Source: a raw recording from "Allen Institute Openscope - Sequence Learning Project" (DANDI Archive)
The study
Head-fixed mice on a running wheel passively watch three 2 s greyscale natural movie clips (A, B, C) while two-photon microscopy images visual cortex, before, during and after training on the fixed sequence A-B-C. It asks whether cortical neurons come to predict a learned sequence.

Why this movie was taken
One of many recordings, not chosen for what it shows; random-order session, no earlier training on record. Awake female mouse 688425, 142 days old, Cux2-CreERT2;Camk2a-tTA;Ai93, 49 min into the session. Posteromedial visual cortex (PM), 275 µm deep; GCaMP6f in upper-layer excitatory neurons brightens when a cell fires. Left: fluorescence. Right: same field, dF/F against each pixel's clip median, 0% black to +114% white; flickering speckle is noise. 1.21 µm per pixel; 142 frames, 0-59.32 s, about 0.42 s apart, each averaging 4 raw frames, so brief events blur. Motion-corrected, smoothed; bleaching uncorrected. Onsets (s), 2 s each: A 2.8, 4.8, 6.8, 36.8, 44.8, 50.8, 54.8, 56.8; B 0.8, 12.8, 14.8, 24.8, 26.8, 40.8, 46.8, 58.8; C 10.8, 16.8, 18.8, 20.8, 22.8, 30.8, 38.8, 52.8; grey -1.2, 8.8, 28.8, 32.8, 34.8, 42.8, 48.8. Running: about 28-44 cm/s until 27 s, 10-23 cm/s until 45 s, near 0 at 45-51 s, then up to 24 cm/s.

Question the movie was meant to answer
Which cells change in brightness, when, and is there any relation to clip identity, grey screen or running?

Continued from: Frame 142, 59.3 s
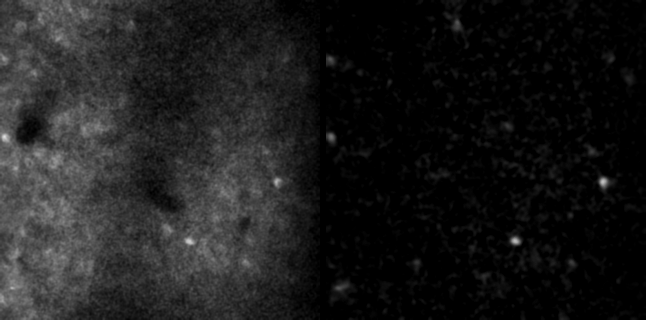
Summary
Upper-layer excitatory neurons in PM fire sparsely against a diffuse neuropil signal. GCaMP6f reports spiking as a fast rise and a slower decay while calcium is cleared. A few somata are bright in most frames, with a median event of about 1.3 s, so the active set turns over within a second or two. Firing continued during grey (0.4, 34.1 and 43.3 s).

The neuropil followed the screen more closely. It averaged about 6% below its median in grey and 1% above in clips, and on leaving grey it rose 12-18 points whichever clip came next: B at 0.8 s, C at 10.8 and 30.8 s, A at 36.8 and 44.8 s. The A at 50.8 s gave a smaller step, because the signal had already recovered in grey. The rise faded during A but lasted through B. Large diffuse peaks at 18.5 and 53.9 s came within C without preceding grey, and the signal was grey-like in A at 56.0 s. Most somata were active in the run of C clips (12-17 at 19.8-20.6 s), about as many as after grey gave way to A at 45.4 s or more.

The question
Largely answered for clip and grey, weakly for running. The best clip-linked neuron is a corner cell that peaked 1.4-1.7 s into seven of eight C clips and about 0.6 s into the other (53-103%). It stayed below about 15% in A, B and grey apart from carry-over after C. Shuffling clip labels, corrected across cells, matched this in fewer than 1 in 1000 draws. The cell beside the small vessel fired late in the first five C clips and hardly in the last three. Two cells preferred A unreliably: an edge cell (2.8, 4.8, 6.8 and 56.8 s) and a far-side cell (2.8, 4.8, 6.8 and 36.8 s). A pair recurred late in B, but also fired in C. In other work nearly all AM-PM neurons are tuned to movie segments (PMC10619982).

Grey lowered activity to about 2-3 active cells, against 4-6 in clips. In clip frames about 6 cells were active at fast running, 4 when slower, 5 near rest and 4 on resuming. This small difference is confounded with the run of C clips. In PM running often correlates with lower activity (PMC8967903), so neither direction can be assumed.

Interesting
1. Leaving grey raised the neuropil for all three clips, more widely than somata. This could be shared visual input or recovery from adaptation. Fairly sure it is screen-linked for A and C, less for the single B; arousal also acts, given the recovery in grey at 49.6 s. Every clip after grey and after every other clip, with pupil tracking, would separate these.

2. The corner cell's late-C response survived changes in running and preceding stimulus. It probably follows one feature of C. Fairly sure it prefers C, since its C clips were spread across the minute, but eight trials are few. More repeats and shifted or cropped clips would identify the feature; training on A-B-C could test whether it starts to fire earlier.

3. One edge cell saturated twice, at 0.4 and 34.1 s, both 1.3-1.6 s into grey, and stayed raised for about 2.5 s after the second. This could be a delayed offset response or spontaneous firing. Low confidence, since it was silent in the other grey periods. A process, probably dendrite, appeared at the same place below it both times, suggesting that it belongs to that cell. Many more grey trials and faster imaging would help.

